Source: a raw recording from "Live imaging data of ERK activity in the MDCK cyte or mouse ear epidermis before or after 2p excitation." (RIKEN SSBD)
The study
2paRAF is an optogenetic RAF1 switch: CRY2 fused to mTagBFP2, which absorbs two-photon light and passes the energy to CRY2. Light recruits RAF1 to the plasma membrane, upstream of ERK. The collection covers MDCK cysts, mouse organoids and living mouse ear epidermis, with baseline, activation scan and follow-up recorded separately; only some are available.

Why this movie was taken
It is the recording after one-photon illumination of all cells (mercury lamp, inferred from the file name; exact time and length unknown, inferred near time 0). A single-cell two-photon activation scan was made 45 min before time 0. MDCK cysts in 3D culture express 2paRAF and the nuclear ERK sensor EKAREV-nls. Left: sensor brightness (CFP + FRET). Right: same field, FRET/CFP ratio, blue 0.70 or less, cyan, green 1.05, yellow, red 1.40 or more (higher means more ERK activity); saturated pixels grey. CFP and FRET identity is inferred. 5 frames, 5 min apart, 0 to 20 min; each a 71-plane stack (1 µm steps, about 136 s), imaged at 840 nm. Panel width 254 µm. Brightness is a maximum projection, ratio is read at the brightest depth, so near and far nuclei overlap; hue outside nuclei is not a readout. Smoothed, not registered.

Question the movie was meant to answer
Does nuclear ERK activity change over 20 min after one-photon illumination of all cells, and if so, when and in which cells or cysts?

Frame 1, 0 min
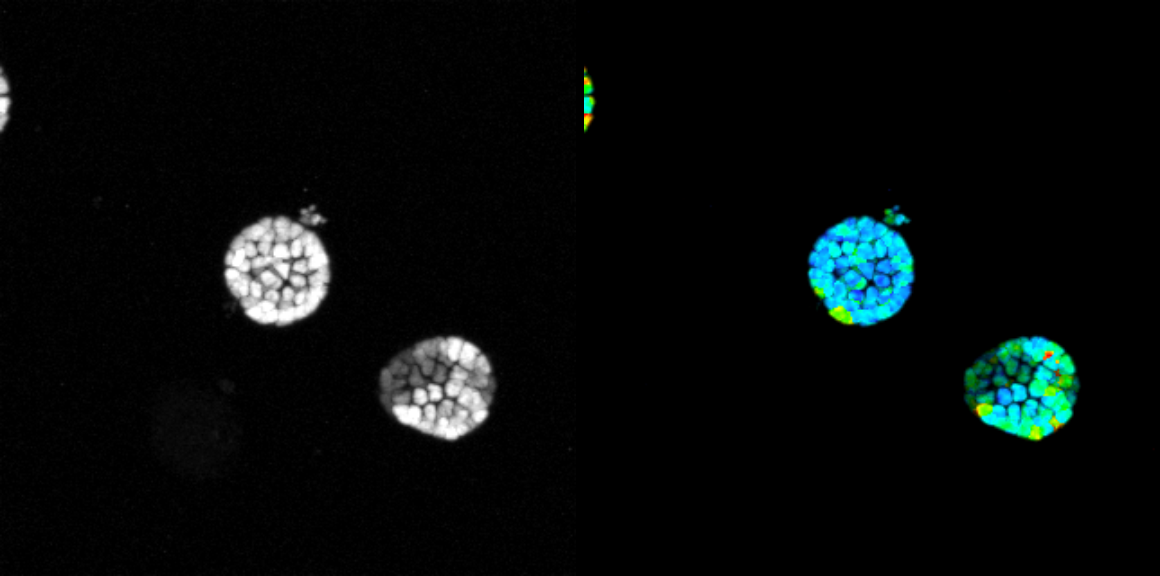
Each MDCK cyst is a hollow ball of polarized kidney epithelial cells, normally a single layer around a fluid-filled lumen. Light acting on CRY2 brings RAF1 to the plasma membrane, where it activates MEK and then ERK. Active ERK entering the nucleus phosphorylates EKAREV-nls, which folds and raises FRET, while phosphatases reverse this, so the ratio reports a kinase-phosphatase balance. Mercury-lamp light can excite CRY2 directly in every cell at once, so a working switch should lift whole cysts, unlike the earlier single-cell two-photon scan. The test is whether that happens, and how uniformly.

At this first stack, nuclear ERK activity is low across most of the round cyst (median ratio about 0.84), with a mid-range ratio in a nucleus or small group at its edge. Its neighbour is more mixed, around 0.92, with a few peripheral cells higher. Sensor brightness also varies there, probably through uneven expression or depth; the ratio should largely correct for amount, though less reliably in dim nuclei. A faint cyst nearby carries too little sensor to read. A separate dark recording of the same field gives nearly the same medians for these two cysts, so here they are still at baseline despite being filmed after the lamp. The neighbour's higher cells were already higher in the dark, which suggests standing differences in ERK activity. The round cyst's higher edge cells were not; they have risen since, perhaps spontaneously or as a remnant of the earlier scan. The cyst at the field edge reads somewhat above its dark level, but only a few of its nuclei are in view.

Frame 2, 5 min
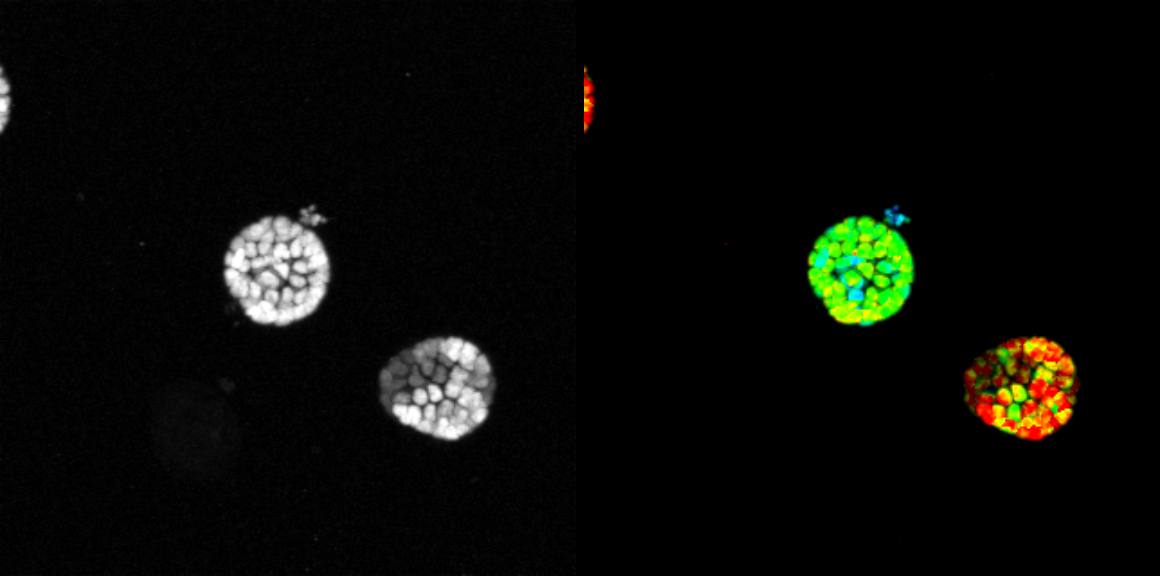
Nearly all readable cells have switched ERK on within five minutes, as expected if the lamp light drove CRY2 to recruit RAF1 in every cell at once. The round cyst rises from low to intermediate nuclear activity (median ratio 0.84 to about 1.09). Its neighbour climbs further, 0.92 to 1.31, so most of its nuclei approach the top of the scale and a small minority reach it; the cyst cut by the field edge rises to a similar height. Sensor brightness barely changes, and the fragments beside the round cyst, probably dying or dead cells, do not rise and some fall, so this is unlikely to be a global ratio shift. The same cysts stayed flat through ten minutes of 840 nm stacks in the separate dark recording, so imaging alone does not explain the jump, although cells without the switch would be needed to exclude a stress response to the lamp.

No front spreads from the initially high cells, and the rise does not depend on distance from them, which favours direct activation, although five-minute sampling could miss fast paracrine relay through EGFR ligands. In the round cyst, one near nucleus rises only slightly and a few neighbouring spots stay low, perhaps from less 2paRAF or stronger phosphatase activity, although some of these spots lie in gaps where a deeper cell is being read. The neighbour's dim nuclei respond as much as its bright ones, so sensor amount does not set the response; the difference between cysts may reflect switch expression or their starting activity.

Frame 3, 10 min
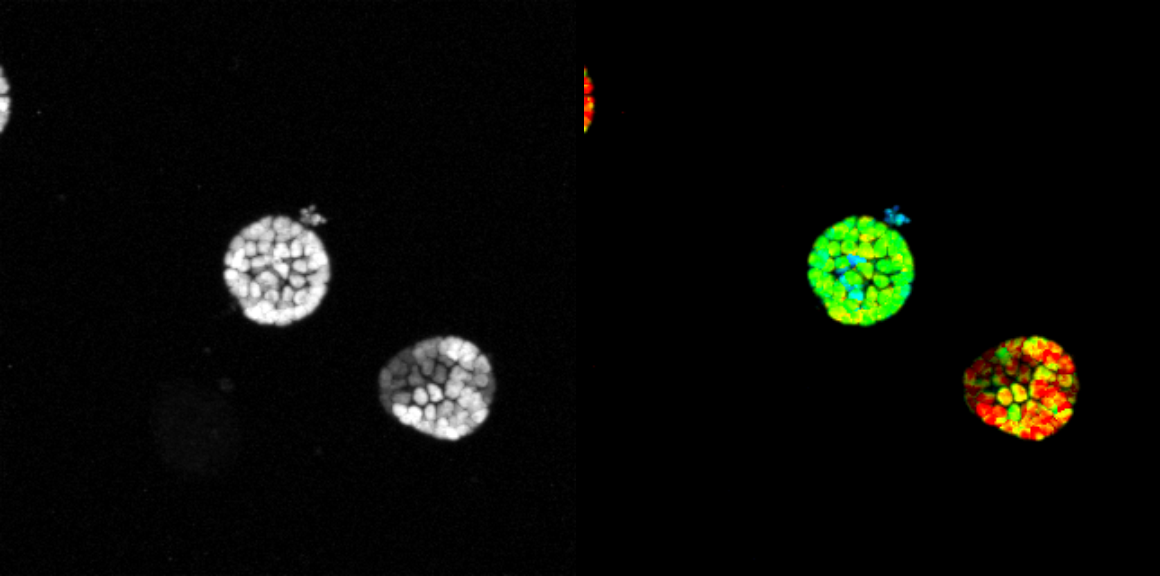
ERK activity has reached a plateau: the rise was essentially complete by 5 min, and over this interval kinase and phosphatase activity roughly balance. The round cyst holds at intermediate nuclear activity and its neighbour stays high, although the few nuclei at the top of the scale could still be changing unseen. Small shifts in single nuclei go both ways and are about the size of the frame-to-frame flicker seen in the dark.

When a CRY2 membrane switch was used in other MDCK cells, recruitment took under 10 s and release about 5 min in the dark [PMC5309899], so RAF1 is probably already leaving the membrane. ERK output may outlast it because MEK and ERK stay phosphorylated for a time. Weak re-excitation of the switch by the 840 nm imaging is a less likely support, because the same cysts did not rise under such stacks in the separate dark recording, although it could still slow the decay of a switch that is already active.

The poorly responding nucleus and the low spots around it in the round cyst persist, as does a less responsive nucleus in the neighbour. That persistence argues for stable cell differences, such as switch level, rather than delayed activation, and no relay from active neighbours has visibly raised them to their neighbours' level.

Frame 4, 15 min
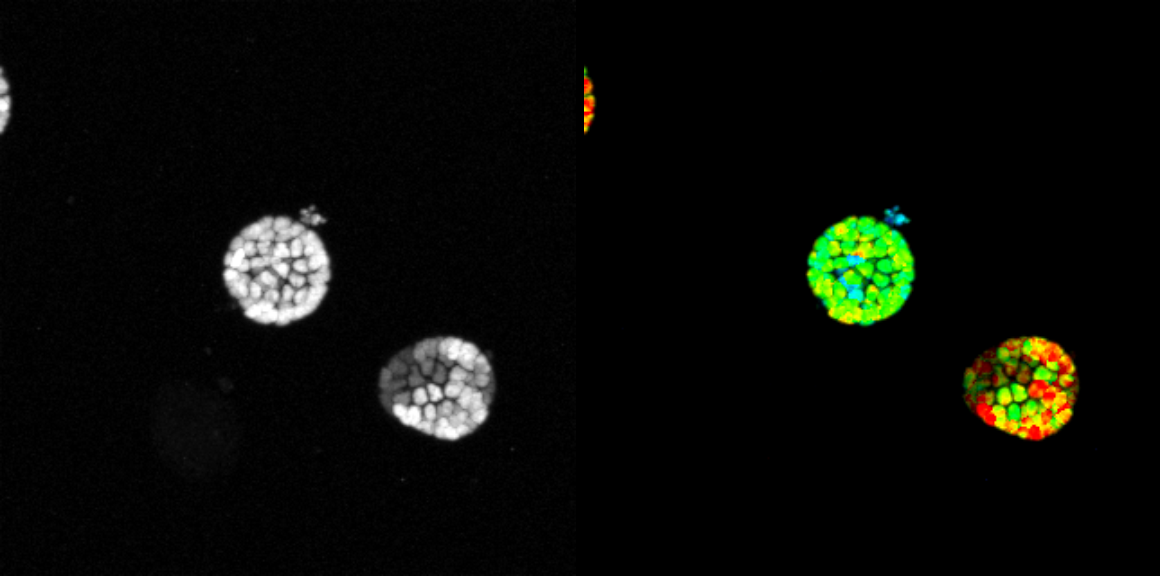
ERK is starting to switch off, cell by cell, so the plateau has ended, most clearly in the strongly activated neighbour cyst, whose median ratio slips from 1.31 to 1.26. About half of its central nuclei fall clearly, many from high toward intermediate activity, and the less responsive nucleus among them falls further. Fewer peripheral nuclei fall clearly, although fewer now sit at the top of the scale, where a modest fall could be hidden. The cyst cut by the field edge also slips, as a smaller share of its visible part stays at the top, but few of its nuclei are in view. The round cyst has barely changed as a whole: it stays intermediate but becomes patchier, with some nuclei slipping lower and a few rising. Its persistently low spots stay low.

Sensor brightness holds and the dead fragments do not fall, which makes bleaching an unlikely cause. Phosphatases are probably now outpacing MEK as CRY2 reverts and RAF1 leaves the membrane; inhibitory feedback from ERK onto RAF1 could add to this. The decline follows no front, and adjacent nuclei diverge, suggesting that each cell sets its own shut-off pace through switch level or phosphatase activity.

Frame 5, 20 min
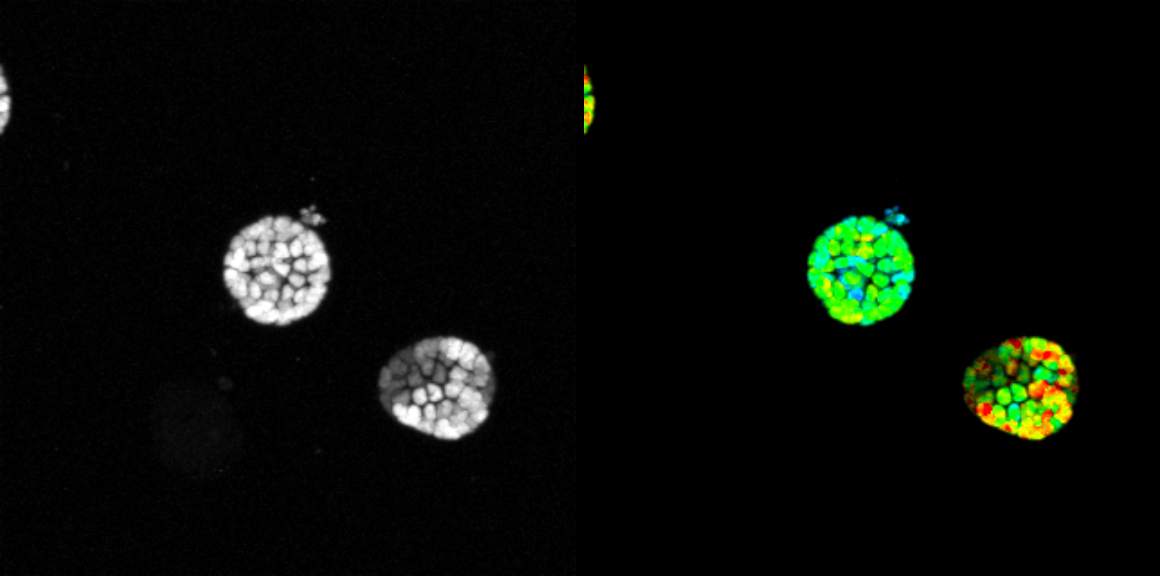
ERK shut-off now reaches the round cyst and deepens in the other two. The round cyst drifts down from intermediate activity (median ratio about 1.08 to 1.02), with more nuclei near the low end, and the cyst at the field edge drops more steeply, from about 1.31 to 1.18. In the neighbour, many peripheral nuclei leave the high range, joining the central nuclei that began to fall earlier, while its less responsive nucleus comes down to just below mid-scale, still above its starting level. A few nuclei stay near the top beside neighbours that have fallen, so cells still differ in how far and how fast they switch off.

Phosphatases are probably outpacing a shrinking RAF1-MEK input as CRY2 reverts, with ERK feedback possibly contributing. Sensor brightness holds, and the dead fragments barely change, so sensor loss is unlikely.

Over 20 minutes, one-photon light was followed by a whole-cyst ERK pulse: on within 5 minutes, held to 10, then slowly declining. A typical nucleus in the round cyst or its neighbour has lost only about a fifth to a third of its rise, and nearly all remain above their starting level, so recovery is incomplete.

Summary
MDCK cells form hollow epithelial cysts. Here they carry a light switch: light acting on CRY2 brings RAF1 to the membrane, RAF1 activates MEK, and MEK activates ERK. ERK phosphorylates EKAREV-nls in the nucleus and phosphatases reverse this, so the ratio follows their balance. At 0 min the round cyst was mostly low, with a few higher cells at its edge, while its neighbour and the cyst at the field edge were mixed; the round cyst and neighbour matched their level in a separate dark recording. By 5 min nearly all readable cells had switched ERK on, to intermediate levels in the round cyst (median ratio about 1.09) and toward the top of the scale in the other two (about 1.3 to 1.4). Activity held to 10 min. Shut-off was visible by 15 min in the neighbour, chiefly its central nuclei, and in the field-edge cyst, and reached the round cyst by 20 min, when a typical nucleus in the round cyst or neighbour had lost only a fifth to a third of its rise. CRY2 reversion and phosphatases probably drive the decline, perhaps with ERK feedback. It occurred despite repeated 840 nm stacks, which also failed to raise ERK in the dark recording, so imaging neither triggered the response nor sustained it fully. Steady sensor brightness argues against bleaching.

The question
Yes, nuclear ERK activity changes. It rises between 0 and 5 min in almost every readable cell of all three cysts, stays up at 10 min, and falls unevenly at 15 and 20 min. One nucleus in the round cyst rises only slightly and a few spots beside it stay low throughout. The movie answers when and where clearly, with the 0 and 5 min frames showing the rise and the 15 and 20 min frames the decline. It answers the cause only partly: the dark recording of the same cysts is flat over 10 min, which rules out imaging alone, but there is no switch-free control for a lamp stress response, and the lamp's exact timing is unknown. Five-minute sampling hides the onset and any fast relay between cells, and values above the top of the scale hide the true peak in a minority of the neighbour's nuclei and in part of the field-edge cyst.

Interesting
1. The poorly responding nucleus and low spots in the round cyst lie close together. They may be sister cells sharing low 2paRAF or high phosphatase activity. I am moderately sure of the persistence, but less sure how many cells are involved, because some spots lie in gaps between near nuclei and depths overlap. Single-plane tracking, lineage marking, mTagBFP2 imaging and repeated illumination would test this.

2. The two cysts with higher starting activity also reach higher peaks, and their baseline difference was already present in the dark. The neighbour's rise is clearly larger than the round cyst's; the field-edge cyst's rise is less certain because its start had drifted up. Within a cyst, cells that start higher do not rise further. More switch per cell could raise both dark leak and light response, or basal EGFR signalling could be higher. With three cysts, one cut off, confidence is low. Comparing mTagBFP2 level, baseline and peak across many cysts, with and without EGFR inhibitor, would separate these.

3. Adjacent cells in the neighbour shut off at different paces, and active cells do not visibly raise low ones. Shut-off may be set within each cell, with little paracrine relay in this window. I am moderately confident of the differing pace, less so of the lack of relay. Faster imaging with a MEK inhibitor added at the peak would measure phosphatase rates; illuminating single cells beside switch-free cells would test relay.

